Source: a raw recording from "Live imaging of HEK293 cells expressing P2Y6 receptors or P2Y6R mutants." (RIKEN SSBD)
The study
The authors study internalization of P2Y6, a Gq-coupled receptor for UDP. This series films HEK293 cells expressing single cysteine-to-serine P2Y6 mutants, one field per mutant, apparently to test each mutant's signalling.

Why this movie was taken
It is the C159S recording. One fluorescence channel, inferred to be a cytosolic calcium indicator (probably Fura-2 at 340 nm, not a ratio), brighter with more calcium; it does not show receptor location. Which cells carry the receptor is unknown. Left: fluorescence, grey, fixed contrast. Right: same field as smoothed dF/F against frames 8-17: dark grey no change; red, orange, yellow, white increasing rises (+25 to +100% or more); blue, light blue falls (-35, -70%); black masked. No bleaching or motion correction: dye fading reads blue, and movement gives paired red and blue edges. 49 frames, 10 s apart (archive value), 0 to 8 min. UDP dose and time are not recorded; addition near 3 min (frames 18-19) is inferred. Scale unknown. No wild-type or empty-vector recording is available.

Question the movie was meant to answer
Does the fluorescence of cells expressing C159S P2Y6 change after UDP, and if so when, in which cells and for how long?

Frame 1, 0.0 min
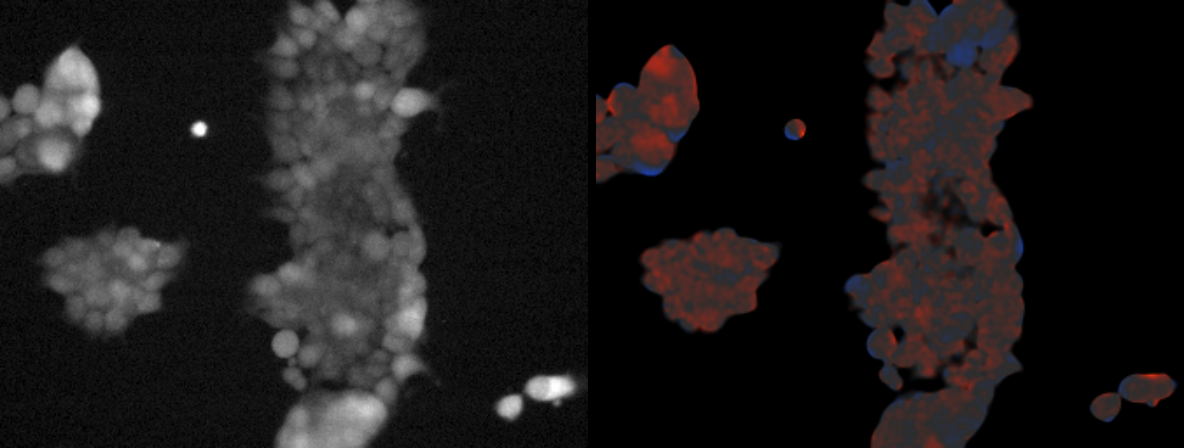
HEK293 cells are growing here as a long sheet with separate islands and a few loose cells, each apparently loaded with a cytosolic calcium dye. P2Y6 sits in the plasma membrane. From other work, UDP binding activates Gq, which switches on phospholipase C-β. The IP3 it makes opens ER channels, so cytosolic calcium rises within seconds. Store-operated entry can prolong that rise, while SERCA and plasma-membrane pumps clear it. The experiment asks whether a receptor with cysteine 159 changed to serine, which removes a reactive thiol, can still drive this chain. HEK293 cells also have native P2Y receptors, so without a control a rise would not by itself prove that the mutant works.

The cells appear to be at rest, before the inferred UDP addition. The faint, patchy excess over the later baseline spreads through every island without a wave or strongly active cells, which fits slow dye fading or drift better than signalling. The lower patch near one end of the sheet could be a cell whose calcium rises later, or just movement; paired edges on the loose round cell point to movement. Bright, rounded cells and mounded clumps probably hold more dye or are thicker, so their brightness does not establish higher calcium.

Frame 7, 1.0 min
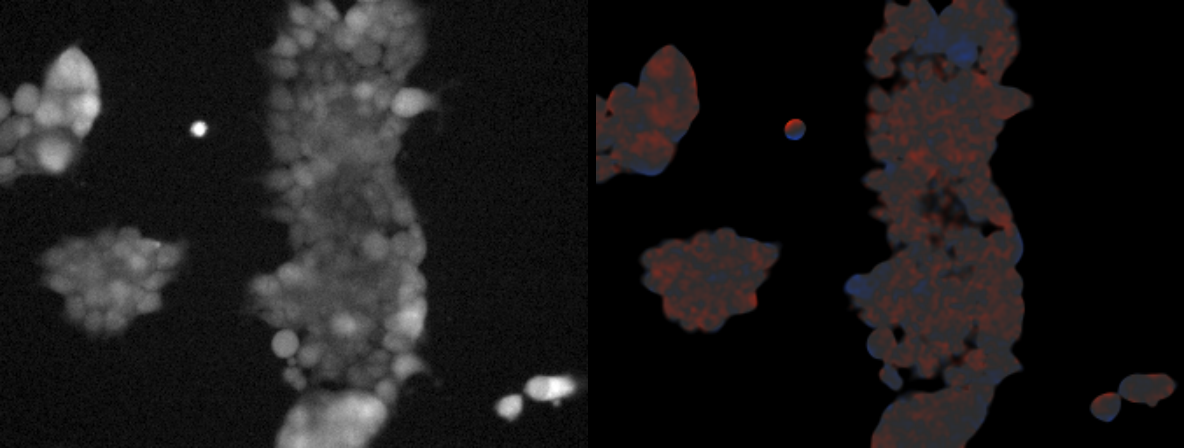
The cells remain mostly at rest, with at most faint hints of stored calcium being released during this minute. The slight excess fades gradually in the sheet and both larger islands. This shared, slow decline fits dye fading, or mild settling of calcium or focus, and one wavelength cannot separate these. Fading cannot explain one spot inside the mounded clump, which brightens by about 6% at 0.3 min and has lost that rise and more by 0.7 min, while cells beside it change smoothly. It could be a small calcium release, though movement in so thick a clump is possible. A patch midway along the sheet also rises by 5-7% for a single frame at 0.3 min and does not spread, so it is at best a weak spontaneous event.

Two small areas, one near the sheet's end and one at its side bulge, stay below their later level. Their cells may brighten or shift before the baseline period. The loose round cell keeps paired rising and falling edges, which supports movement. Mostly quiet cells now give a usable starting point for judging the UDP response.

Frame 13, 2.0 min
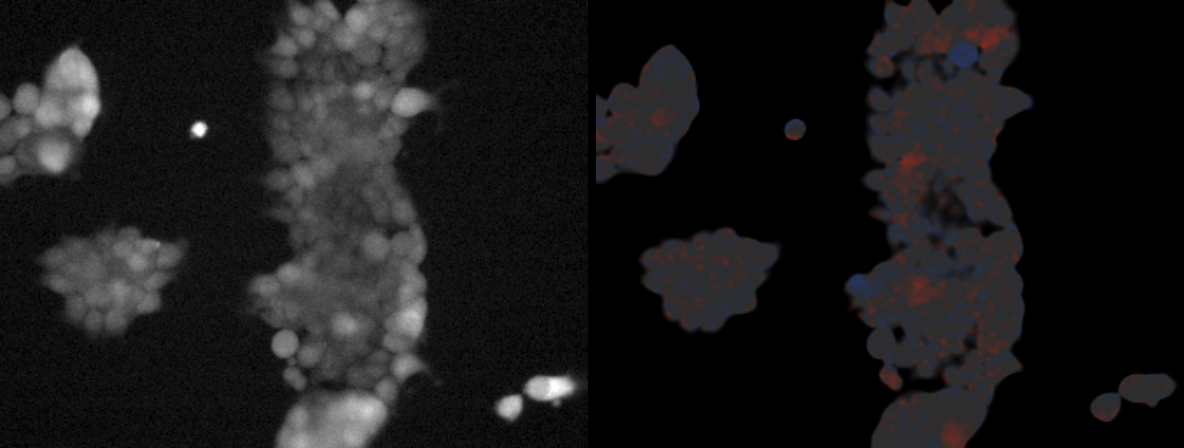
A few cells now appear to release small, brief pulses of calcium on their own while most of the sheet stays at rest. One spot in the mounded clump brightens at 1.3 min and has largely faded by 1.5 min. Two cell-sized patches in the sheet rise together at 1.8 min and persist, weaker, at 2.0 min, when others stand out near the sheet's end and in the bright lower clump. They lack paired falling edges, so calcium explains them better than movement. They are weak and scattered and do not spread as a wave. Since UDP is probably not yet present, they may reflect spontaneous IP3-driven release, or nucleotides leaking from neighbours onto native or mutant receptors.

The resting state is therefore less quiet than I suggested. The general excess has gone, partly because these frames now belong to the baseline. The two persistently low areas must brighten later within that baseline, probably before UDP.

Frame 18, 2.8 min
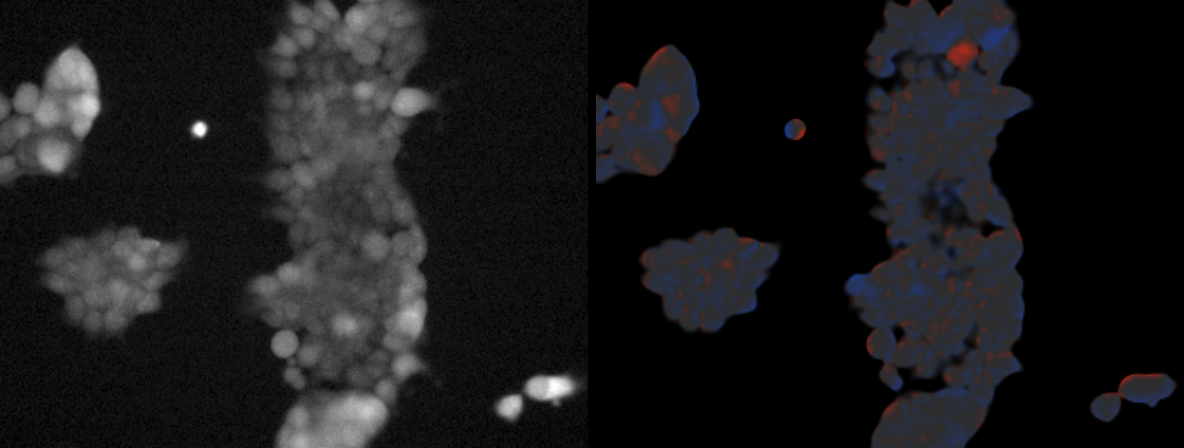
Two single cells now fire strong calcium transients while their neighbours stay near rest. The cell at the tip of the sheet's side bulge jumps at 2.5 min, falls most of the way by 2.7 min and is back to its low level by 2.8 min. Near the sheet's end, another cell starts rising at 2.5 min, peaks at 2.7 min at close to double its baseline, and is already falling. Store release followed by rapid SERCA and plasma-membrane pumping probably explains these pulses of a few tens of seconds.

These are the two areas that looked persistently low: their own spikes raise the baseline average, so their resting level reads as a deficit and their true rises are underestimated. That settles my early doubt about movement.

The weaker patch midway along the sheet shifts about one cell toward the free edge, then fades by 2.5 min, perhaps a local signal between neighbours. With no shared onset, UDP probably has not arrived, so isolated spikes later cannot be credited to C159S.

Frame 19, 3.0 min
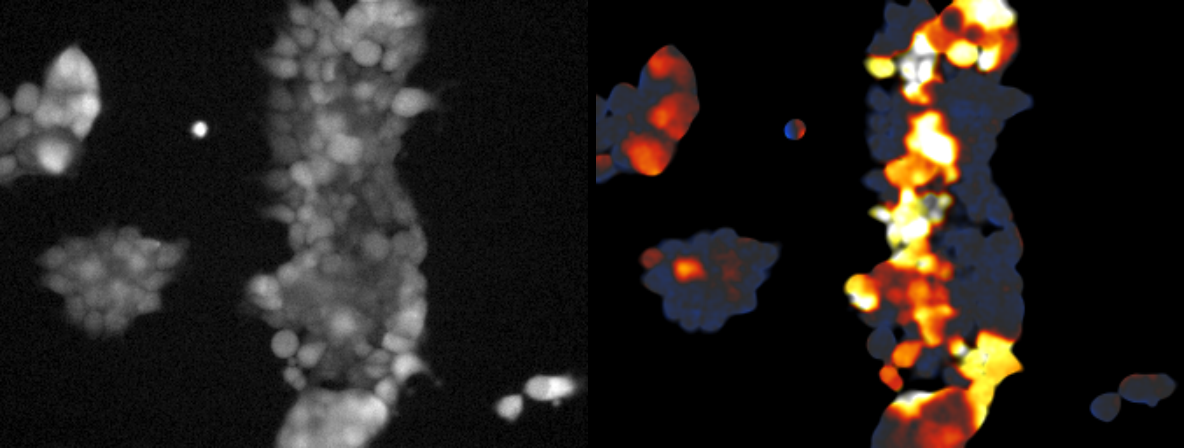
Many cells in separate groups now raise cytosolic calcium within a single 10 s interval, the first shared onset in the movie, so UDP has probably arrived. In the same interval the light from the cell-free medium falls by about a third, which fits fluid being added, and cells in sister recordings of other mutants first rise together at this same frame. Gq and phospholipase C-β most likely drive IP3-dependent store release, which can act this fast. Nearly half the area of the sheet rises by more than 20%. About a third of the responding area gains over 75%, but only about a tenth more than doubles, mainly in the sheet. The lower clump, patches in the upper island and a few cells in the other island rise less.

The response is mosaic, with a broad strip along one side of the sheet and the loose pair still quiet. Responders beside silent cells, and active groups at both ends of that strip, fit uneven receptor expression better than one advancing front, though delayed responses remain possible. Unchanged neighbours argue against a focus or lamp artefact. C159S probably signals, but native receptors, such as the Gq-coupled P2Y1 of HEK293 cells (PMC12222587), or ATP released by fluid addition could contribute. Both earlier spiking cells respond, and so does every spot that flickered beforehand, so the cells active at rest belong to the responding set.

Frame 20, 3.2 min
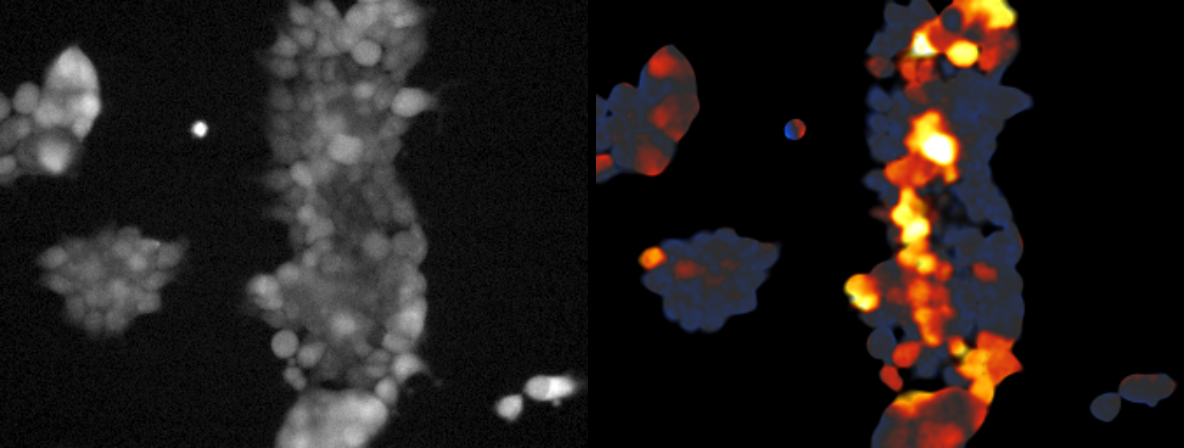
Many responders are already clearing their calcium, so in these cells the synchronous release was a short pulse. Cell groups near the sheet's upper end and midway along it fall from about double their baseline to a small rise or near rest within 10 s. The lower-end group drops by about half, and the upper island loses most of its rise in places. SERCA and plasma-membrane pumps probably now outpace release, as IP3 receptors inactivate or stores empty.

Other cells lose calcium much more slowly: one bright cell in the upper half of the sheet stays well above double its baseline, a chain below it declines only partly, and the lower clump remains raised. Continuing IP3 production or store-operated entry could slow their fall, and differences in receptor number could explain the mixed durations.

Late rises are few: a cell on the lower island's margin strengthens to about half above its baseline, and one in the quiet strip rises weakly. These could be delayed responses or spontaneous pulses. Most of that strip stays at rest, which weakens the idea that it was merely slow.

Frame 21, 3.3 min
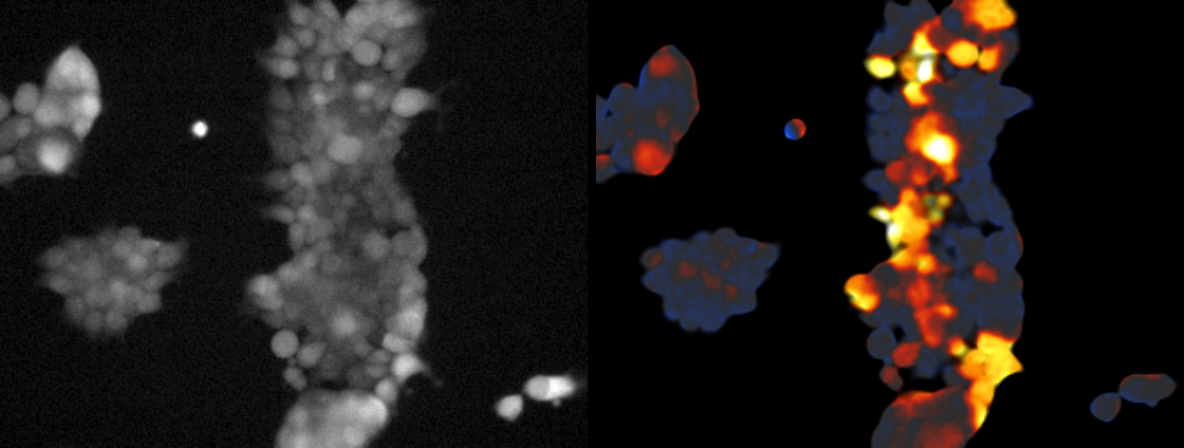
The cells that had just cleared their calcium release it again together, so the response is not a single pulse. Near the sheet's upper end, margin and interior cells climb within 10 s from a faint rise to nearly or just over double their baseline. Midway along the sheet, free-edge cells return from near rest to +80-90%, and the lower-end group recovers most of what it lost. These are the cells that fired at 3.0 min, so this is a second release about 20 s after the first, not a late start. Their IP3 receptors have probably recovered from inactivation, and their stores still hold calcium, which points to oscillation rather than exhaustion. Separate groups probably fire together because UDP started them together; a shared ATP signal is possible but is not needed.

The brightest upper cell falls further without pulsing, though it is still above double, suggesting a continued but waning drive. The lower island's margin cell has already recovered, and the upper island fades except for one patch that strengthens in step with the sheet. Most of the quiet strip and the loose pair still do not respond, which strengthens the case for uneven receptor expression.

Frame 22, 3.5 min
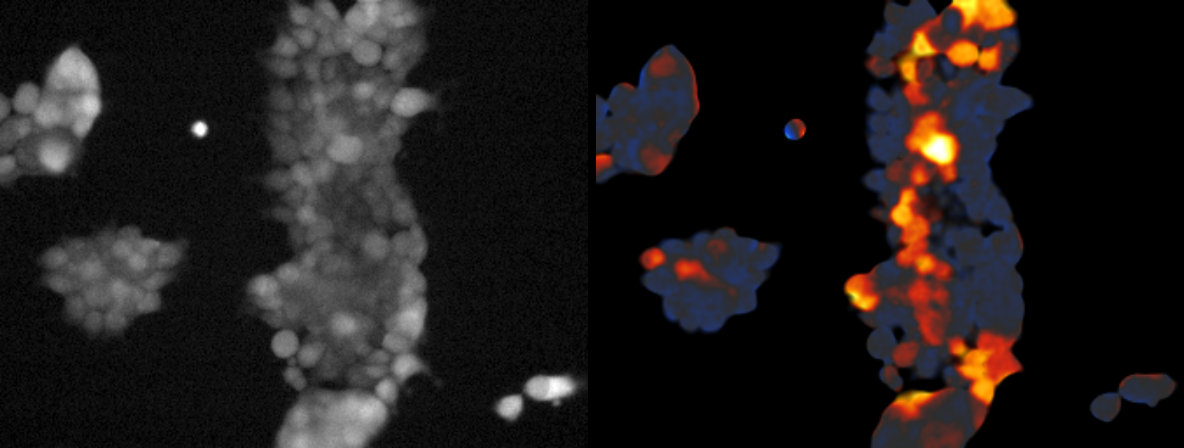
The cells' second shared burst of calcium ends as fast as the first, so release is now repeating about every 20 s. The free-edge cells midway along the sheet drop from about +90% to near rest within 10 s, as do cells near the upper end, and the lower-end group falls by half. IP3-receptor inactivation probably stops each release abruptly while SERCA and plasma-membrane pumps keep working. High and low frames alternate, the fastest rhythm that 10 s sampling can show, so the true period could be shorter. Flat neighbours in the quiet strip rule out lamp flicker.

Other cells decline without pulsing. The brightest upper cell is slipping steadily from about +140% at 3.0 min to about +105%, and a chain of cells below it remains moderately raised, consistent with IP3 production or store-operated entry that is fading rather than constant.

Some activity runs against this rhythm: part of the lower clump strengthens, and a margin cell and an interior group rise in the lower island. The margin cell probably fired at 3.2 min too. The quiet strip's weak responder has recovered, and most of its neighbours remain at rest, as does the loose pair.

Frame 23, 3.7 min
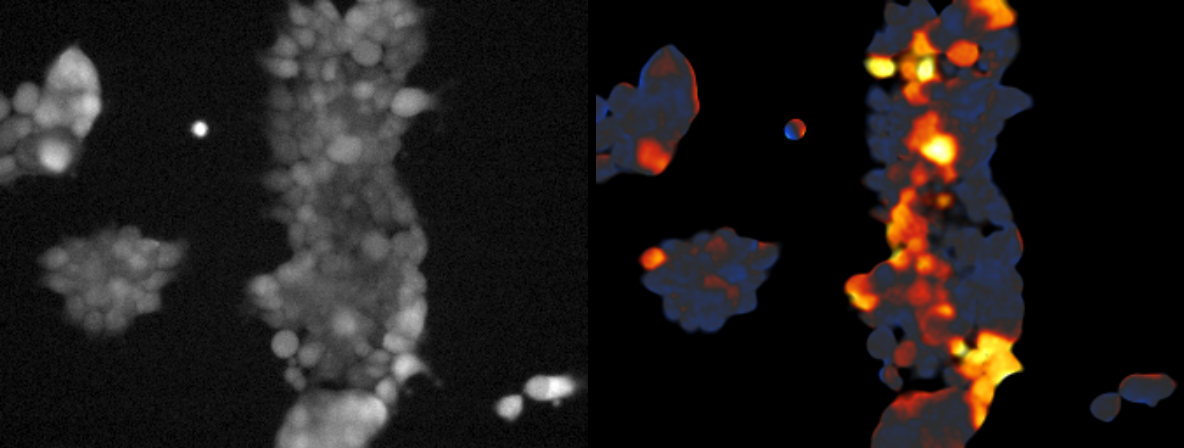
Calcium rises together for a third time in many of the cells that fired at 3.0 and 3.3 min, so these oscillations are still largely in step. Near the sheet's upper end, a margin cell and an interior cell go from a faint rise to about +80% within 10 s. The lower-end group strengthens again, and some free-edge cells midway along the sheet rise anew. Repeated release and reuptake, driven by persistent IP3 and cycling IP3-receptor inactivation, probably explains this, and cells started together by UDP need no signal between them to stay together for a few cycles. Others have slipped out of phase: near the opposite margin one cell falls to near rest, while the protruding free-edge cell and two interior cells midway along skip this beat, perhaps because their cycles are a little longer.

The brightest upper cell continues its smooth decline, now just below double its baseline, as a fading IP3 signal or calcium entry would produce. The lower clump weakens, as does the lower island's interior group, whereas that island's margin cell stays raised and one patch in the upper island strengthens. The quiet strip and loose pair remain unresponsive, so activity stays within the regions that responded at first.

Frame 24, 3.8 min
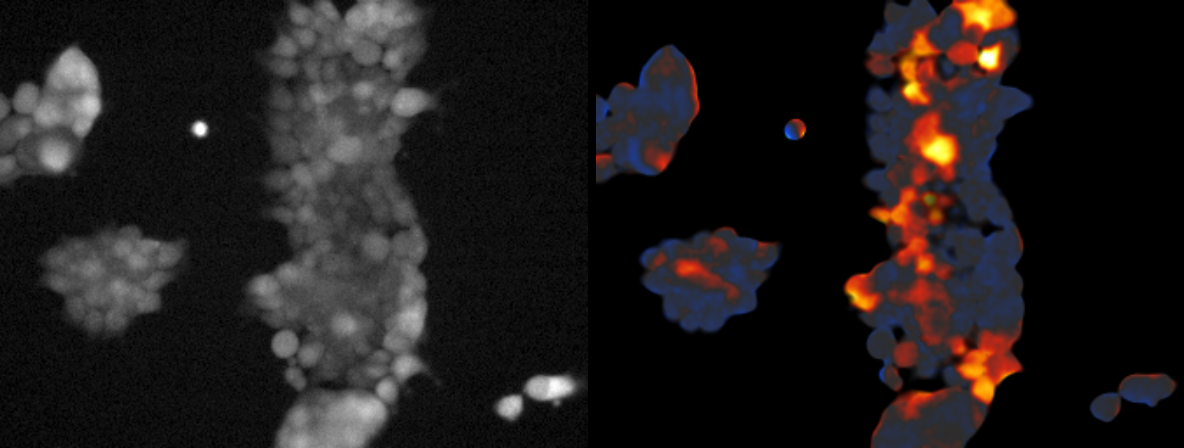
Two sets of cells now alternate: those that fired together at 3.7 min clear their calcium, while others fire between their beats. Near the upper end, the margin and interior cells fall from about +80% to a faint rise within 10 s, and the lower-end group drops by more than half. A cell next to the opposite margin goes from near rest to nearly double its baseline, and the cell just below the fading interior one strengthens. Midway along, the protruding free-edge cell and the two interior cells rise as another edge cell recovers. This fits cells that began in step but cycle at slightly different rates through IP3-driven release, IP3-receptor inactivation and pumping. Local ATP release could recruit some neighbours, but no front is visible.

Total activity is easing as well as alternating, since the successive shared peaks are smaller. In the lower island, the margin cell returns to rest while an interior row rises again, its second rise since 3.5 min, so that group probably still has calcium in its stores. The upper island's patch weakens. The brightest upper cell falls smoothly to about +80%, so its drive or calcium entry is waning. Most of the quiet strip and the loose pair remain unresponsive.

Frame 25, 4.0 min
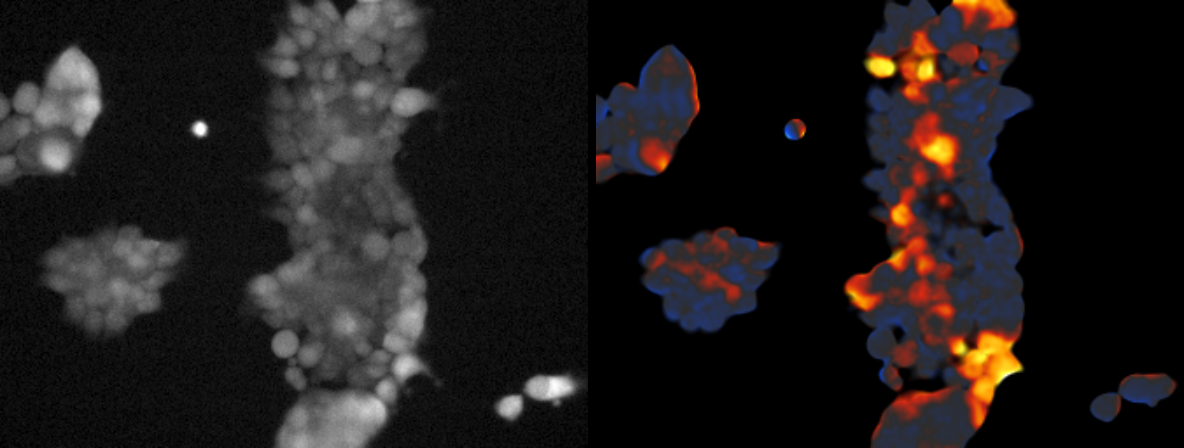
The main set of oscillating cells releases calcium for a fourth time, about a minute after the first shared burst and still in step. Near the sheet's upper end, the margin and interior cells that fell at 3.8 min are back to about +60-70%, while the cell below the interior one fades and the opposite-margin cell drops from its peak to near rest. The lower-end group strengthens again, as does the upper island's patch. Neighbours with opposite timing fit separate cycles of IP3-receptor opening, inactivation and store refilling. High-low-high over 20 s is the fastest cycle this sampling can register, so the true period may be shorter.

The peaks keep shrinking: the lower-end group and the upper-end cells each reach less than at 3.0 or 3.3 min, so less calcium is being released per cycle, probably as IP3 falls or stores refill incompletely. Midway along the sheet, the protruding free-edge cell and the two interior cells recover, while a cell farther down that edge rises. The brightest upper cell continues down to about +70%, half its starting rise. Most of the quiet strip and the loose pair stay unresponsive.

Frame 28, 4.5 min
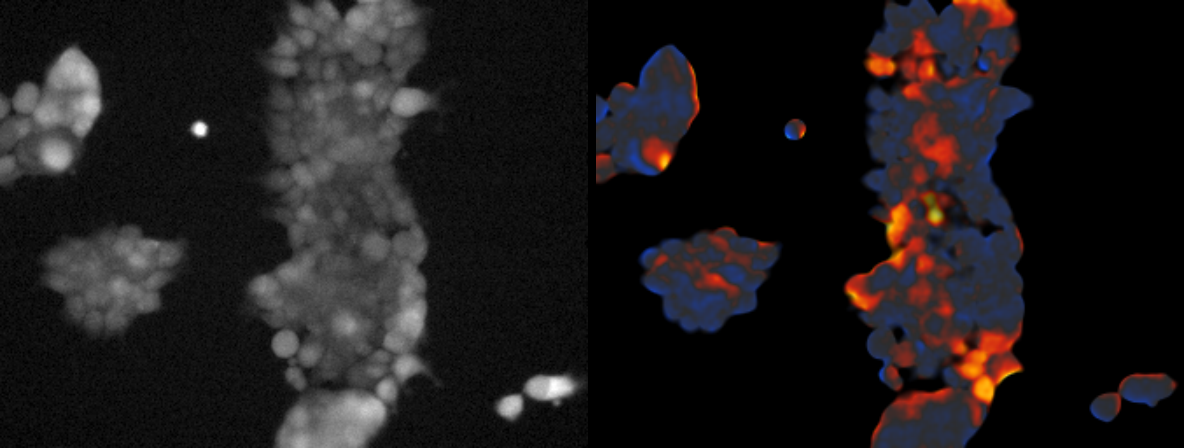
Oscillating cells keep alternating, in two sets with opposite timing, while the slowest single calcium signal winds down. Near the sheet's upper end, the margin cell drops at 4.2 min, rebounds at 4.3 min and partly falls by 4.5 min. The lower-end group follows the same rhythm at about half its first size, high at 4.3 min and low at 4.2 and 4.5 min. Two interior cells midway along do the opposite, firing together at 4.2 and 4.5 min and nearing rest between. Opposite timing beside steady quiet cells rules out lamp flicker and fits local cycles of IP3-receptor opening, inactivation and store refilling. The pair's shared timing hints at coupling, though 10 s sampling could disguise faster rhythms. A protruding free-edge cell fires strongly at 4.2 min; a nearby edge cell follows at 4.5 min.

The brightest upper cell reaches about +25%, ending a smooth fall that began at 3.0 min, so its sustained drive or calcium entry is probably waning. The lower island's margin cell fires at 4.2 min and its interior row rises briefly at 4.3 min. The upper island's patch now has a paired fall, so movement may exaggerate its rise. The quiet strip and loose pair remain unresponsive.

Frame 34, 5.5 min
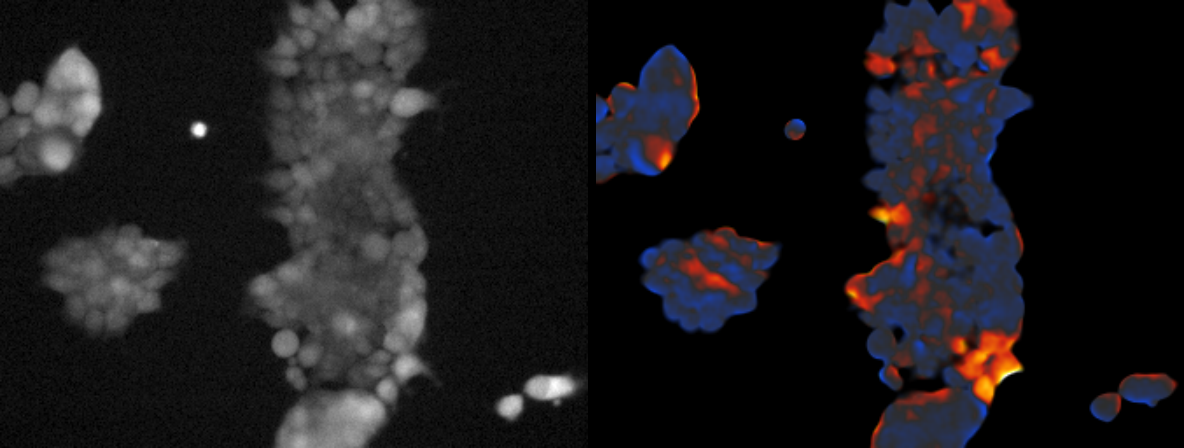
Calcium oscillations continue in a shrinking set of cells, and some are slowing. At the free edge midway along the sheet, one cell fires at 4.5, 4.8 and 5.2 min, while the protruding cell beside it rises at 4.7, 5.0 and 5.5 min. The interior pair fires together again at 4.8 min, barely rises at 5.2 min, then brightens mainly in one cell at 5.3 min, which weakens my hint of coupling. Falling IP3 or incomplete store refilling could lengthen the recovery between releases.

Near the upper end, a cell by the margin fires at 4.7 and 5.2 min, with a smaller rise at 5.5 min. The lower island's interior row rises at 4.8 min and again by 5.5 min.

The moderate rise within the sheet's upper half gradually fades, as sustained drive or entry probably wanes. The lower-end group has its last clear shared pulse at 4.7 min and then settles at about 20% above baseline. Its release cycle has probably damped out, leaving a slow residue that could be calcium entry or changed cell shape. Quiet cells drift slightly lower, probably through dye fading, and the loose pair remains unresponsive.

